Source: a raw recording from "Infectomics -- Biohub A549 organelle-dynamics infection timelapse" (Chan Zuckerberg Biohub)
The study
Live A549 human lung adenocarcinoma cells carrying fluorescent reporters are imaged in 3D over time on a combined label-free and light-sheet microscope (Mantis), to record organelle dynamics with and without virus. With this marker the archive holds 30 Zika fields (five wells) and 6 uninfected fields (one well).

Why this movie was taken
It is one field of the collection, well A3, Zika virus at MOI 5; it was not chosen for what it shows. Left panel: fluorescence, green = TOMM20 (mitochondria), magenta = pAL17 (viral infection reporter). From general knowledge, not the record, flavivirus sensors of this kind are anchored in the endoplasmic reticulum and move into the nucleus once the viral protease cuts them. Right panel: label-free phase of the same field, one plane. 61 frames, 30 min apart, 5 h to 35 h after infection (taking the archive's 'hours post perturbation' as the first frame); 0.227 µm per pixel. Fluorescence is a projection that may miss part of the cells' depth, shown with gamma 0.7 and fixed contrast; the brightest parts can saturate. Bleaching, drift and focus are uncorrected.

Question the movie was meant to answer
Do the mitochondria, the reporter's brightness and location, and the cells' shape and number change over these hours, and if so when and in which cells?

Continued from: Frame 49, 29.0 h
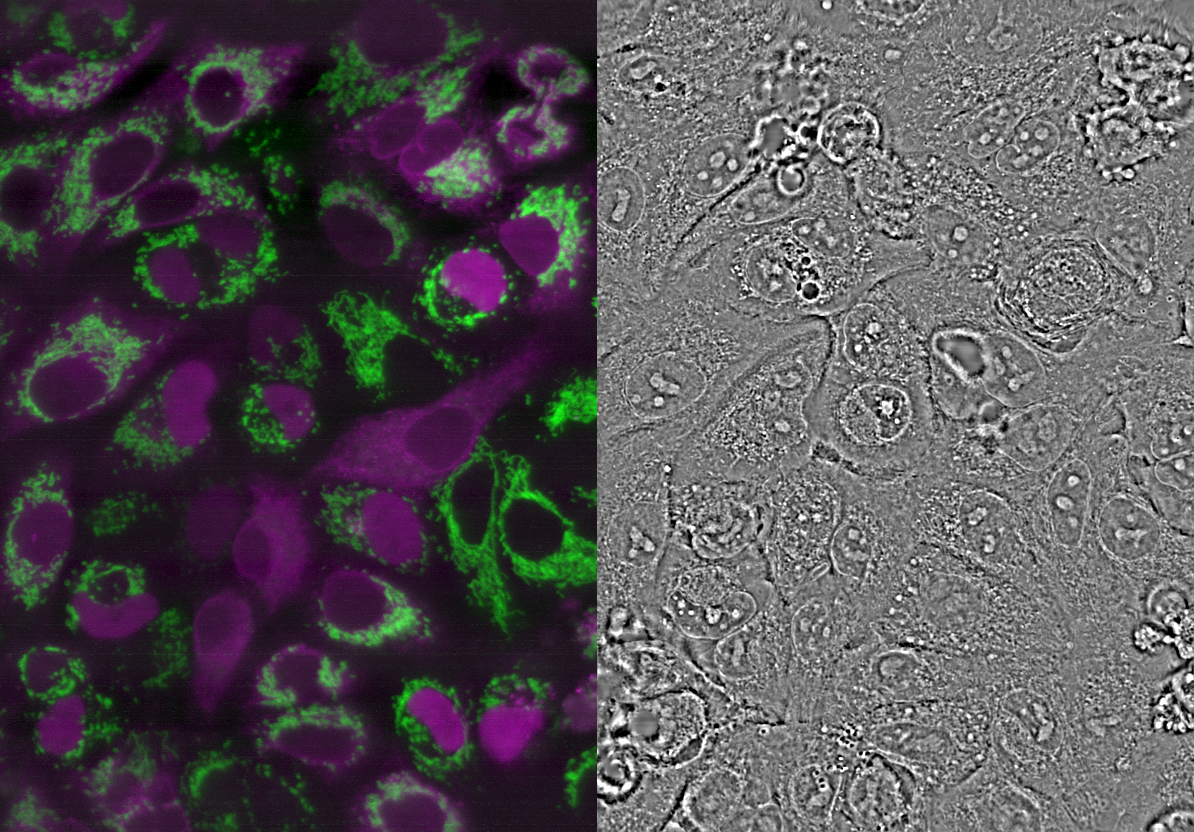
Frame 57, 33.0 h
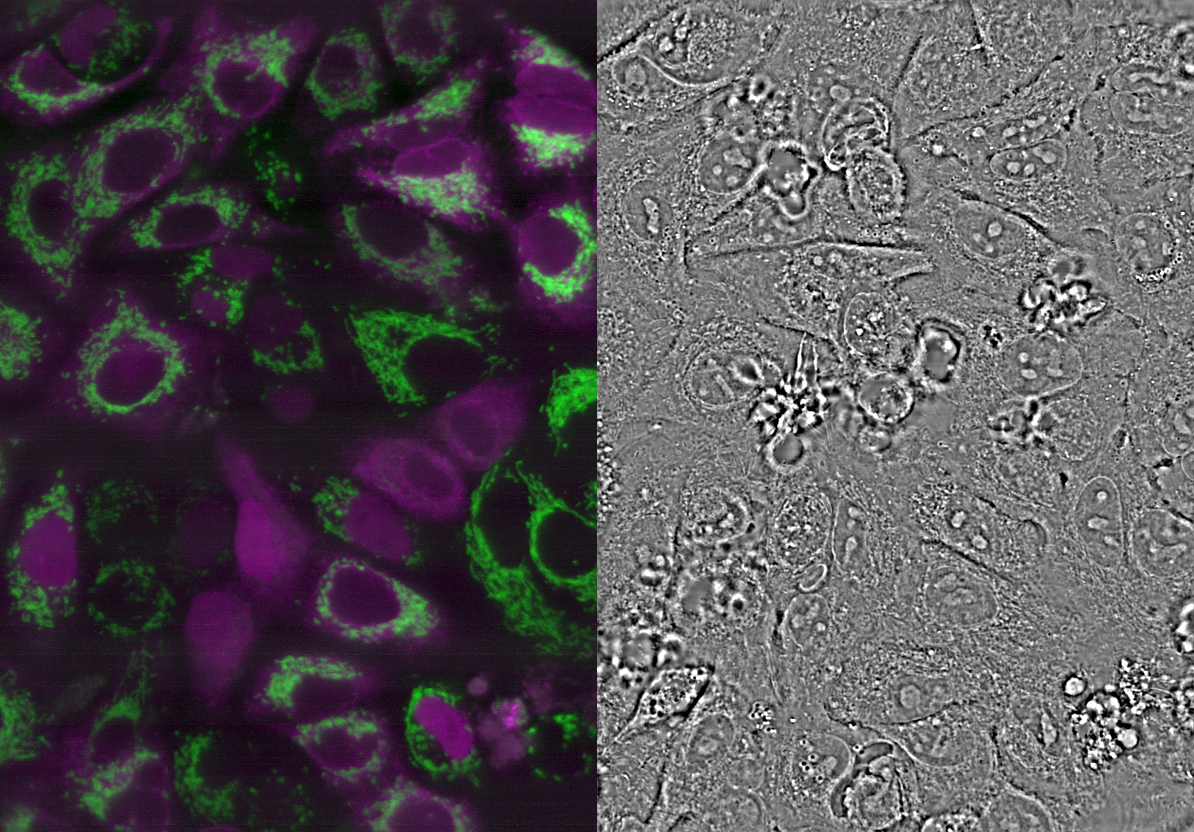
Death now overtakes many of the bright-nucleus cells. Three lower-left cells go first, between 29.5 and 31.0 h, including the one with the crescent nucleus that had respread. The right-hand rounded cell shrinks with its nucleus still pAL17-positive at 30.5 h, then breaks down by 31.0 h. The cell with the notched nucleus and one lower-right cell follow by 31.5 h. Each leaves clustered blebs and little reporter. The right-hand nucleus began to rise around 10 h, peaked near 15 to 16 h and dimmed by more than half before failing, whereas the notched cell lasted only about seven hours after its rise began: a variable delay, then collapse within half an hour, probably after apoptosis. The beaded cell loses its TOMM20 ring and rounds by 33.0 h. Uninfected fields show no comparable deaths, which supports infection as the cause without proving it in each cell, since the bright lower-edge cell survives. The leftmost central nucleus has also survived, its pAL17 nearly gone.

The large cell with mainly cytoplasmic pAL17, the dim-nucleus partner, instead rounds and divides by 33.0 h, as does an upper-edge cell. The 28.0 h daughters gain nuclear pAL17, fastest from about 31.5 h, too late for simple post-mitotic import. Most TOMM20-only cells remain filamentous, but one at lower right shows a ring of short beads from 31.5 h.

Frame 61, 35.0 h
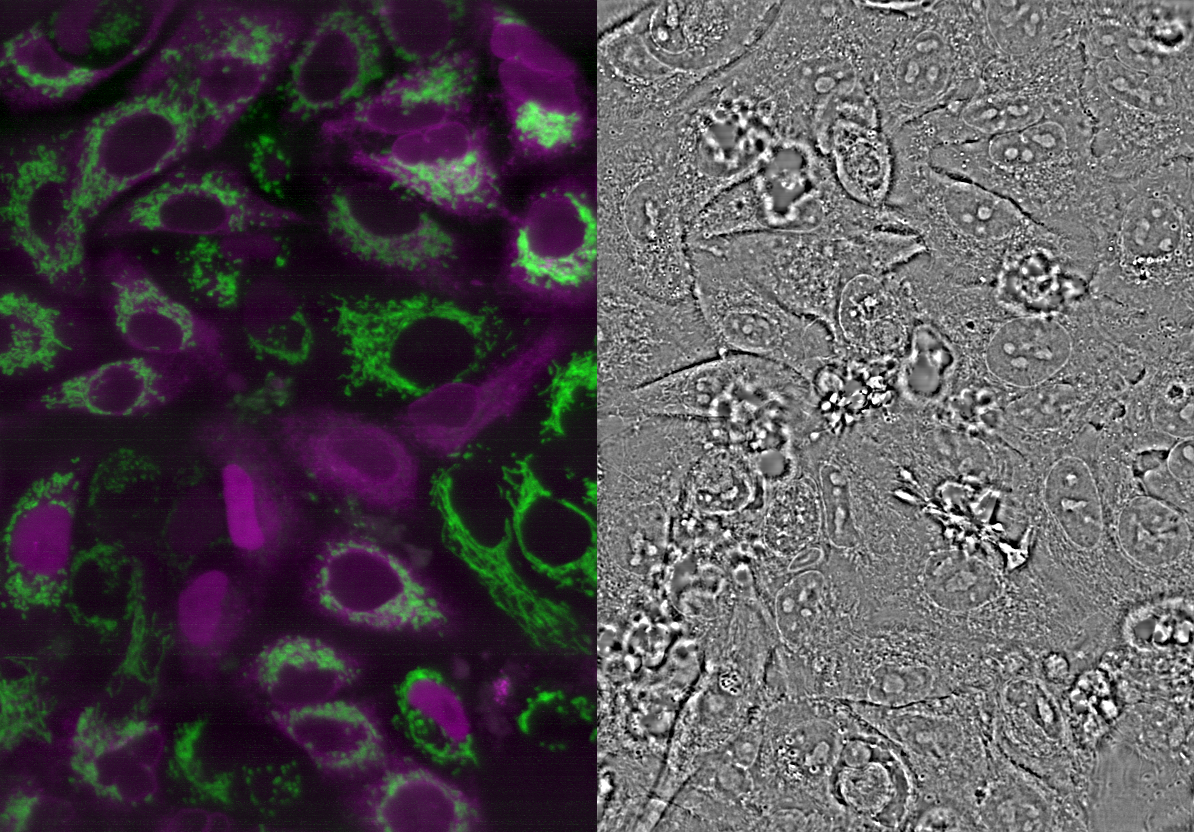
Infection-like death and normal proliferation continue side by side to the end. The beaded central cell, rounded at 33.0 h, is blebbed remains with a TOMM20 smear by 33.5 h. A still-spread cell beside a ringed neighbour, its nuclear pAL17 raised since about 22 h, breaks down in the same half hour, so visible rounding need not precede lysis. Meanwhile a ringed cell left of centre rounds at 34.0 h, divides by 34.5 h and is flattening by 35.0 h.

In both 28.0 h daughters, pAL17 concentrates into sharply bounded nuclei by about 34 h. Nuclear signal has roughly doubled in the upper one since 31 h and risen by about half in the lower, while bleaching should dim both. So long after division, cleavage is likelier than post-mitotic import, and these late risers may be newly infected. The dim-nucleus partner's daughters respread with substantial cytoplasmic pAL17 and visible nuclear rims.

Overall, sustained nuclear pAL17 often preceded mitochondrial fragmentation and death, but bright survivors remain. Most TOMM20-only cells stay filamentous, though one at lower right keeps a ring of short beads; their lack of pAL17 says nothing about infection, because such cells also occur in uninfected wells. Those wells show no nuclear rises or death wave like this one, so Zika is the likely cause at the level of the layer.

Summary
A549 cells use TOMM20-labelled mitochondrial networks that reorganise as they divide and spread. If pAL17 works like related flavivirus sensors (PMC9640912), viral protease frees it from the ER to enter the nucleus. From 5 to 10 h the layer mainly proliferated. Mitochondria dispersed at mitosis and re-formed around daughter nuclei within about an hour, while respreading cells narrowed the gaps, nearly covering them by 16 h. From about 10 to 15 h, nuclear pAL17 rose in at least five followed cells, most strongly (nearly threefold) in the right-hand ringed cell, whose mitochondrial ring fragmented only around 16 to 18 h. Other nuclei rose from about 22 h onward. Retraction pockets appeared from 18 h, but several cells respread by 24 to 27 h. Abrupt reporter loss marked two deaths at 20.5 h, scattered ones from 26.5 h and a larger wave from 30 to 33.5 h, at least thirteen in all. Division continued throughout. Two uninfected fields showed neither the nuclear rises nor the death wave, and the brightest nuclei there only dimmed. Slow nuclear accumulation therefore often preceded sudden collapse, probably through infection, though not every bright cell died.

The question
Largely answered. Reporter: sustained nuclear rises are clear between 8.5 and 15 h in the right-hand ringed cell, the lower-edge cell and the central group, later in cells at lower right and left of centre, and after 31 h in daughters born at 28.0 h. Mitochondria: fragmentation followed the rise in the ringed cell (12.5 versus 21.5 h); most of the central group had too little TOMM20 to judge. Shape: infection-like change was retraction, nuclear indentation, rounding and lysis (18.5 to 35.0 h), while mitosis caused separate, reversible rounding (7.5 h). Number: cells were both gained and lost, and I made no net count. Early nuclear signal and the fading of cytoplasmic puncta also occur without virus, so neither marks infection. TOMM20-only cells occur in uninfected wells too, so their darkness probably means no reporter. Bleaching, saturation and bright survivors limit the reporter as a single-cell test. Viral staining is still needed.

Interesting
1. Retraction was reversible but not protective. The bright lower-edge cell was ringed by pockets at 21.5 h, respread by about 24 h and survived to 35.0 h. The beaded central cell and a lower-left cell also respread, yet died at 33.5 h and about 30 h. Adhesion may fail temporarily before any commitment to death. I am sure of the recoveries, not their cause. Test with adhesion, caspase and membrane-integrity reporters.

2. Some bright nuclei were bent around a pAL17-poor zone bordered by short mitochondria, at lower left by 16 to 18 h and left of centre by 28 to 29 h. Zika replication complexes gather on one side of the nucleus in A549 cells (PMC13288479), so these zones may be replication compartments; vacuoles are the alternative. Confidence is moderate. Test with NS3 or double-stranded RNA staining and an ER marker.

3. The five early bright-nucleus cells were not seen dividing, whereas two dim-nucleus sisters born at 9.0 h divided again by 28.0 and 33.0 h. Infection might block cell-cycle entry, or resting cells might simply accumulate reporter. Division gives no lasting protection: a cell born at about 11 h later brightened and died, and the 28.0 h daughters brightened too. Confidence is low because few cells were followed. Test with FUCCI, lineage tracking and viral staining, comparing mock infection and a cleavage-resistant reporter.

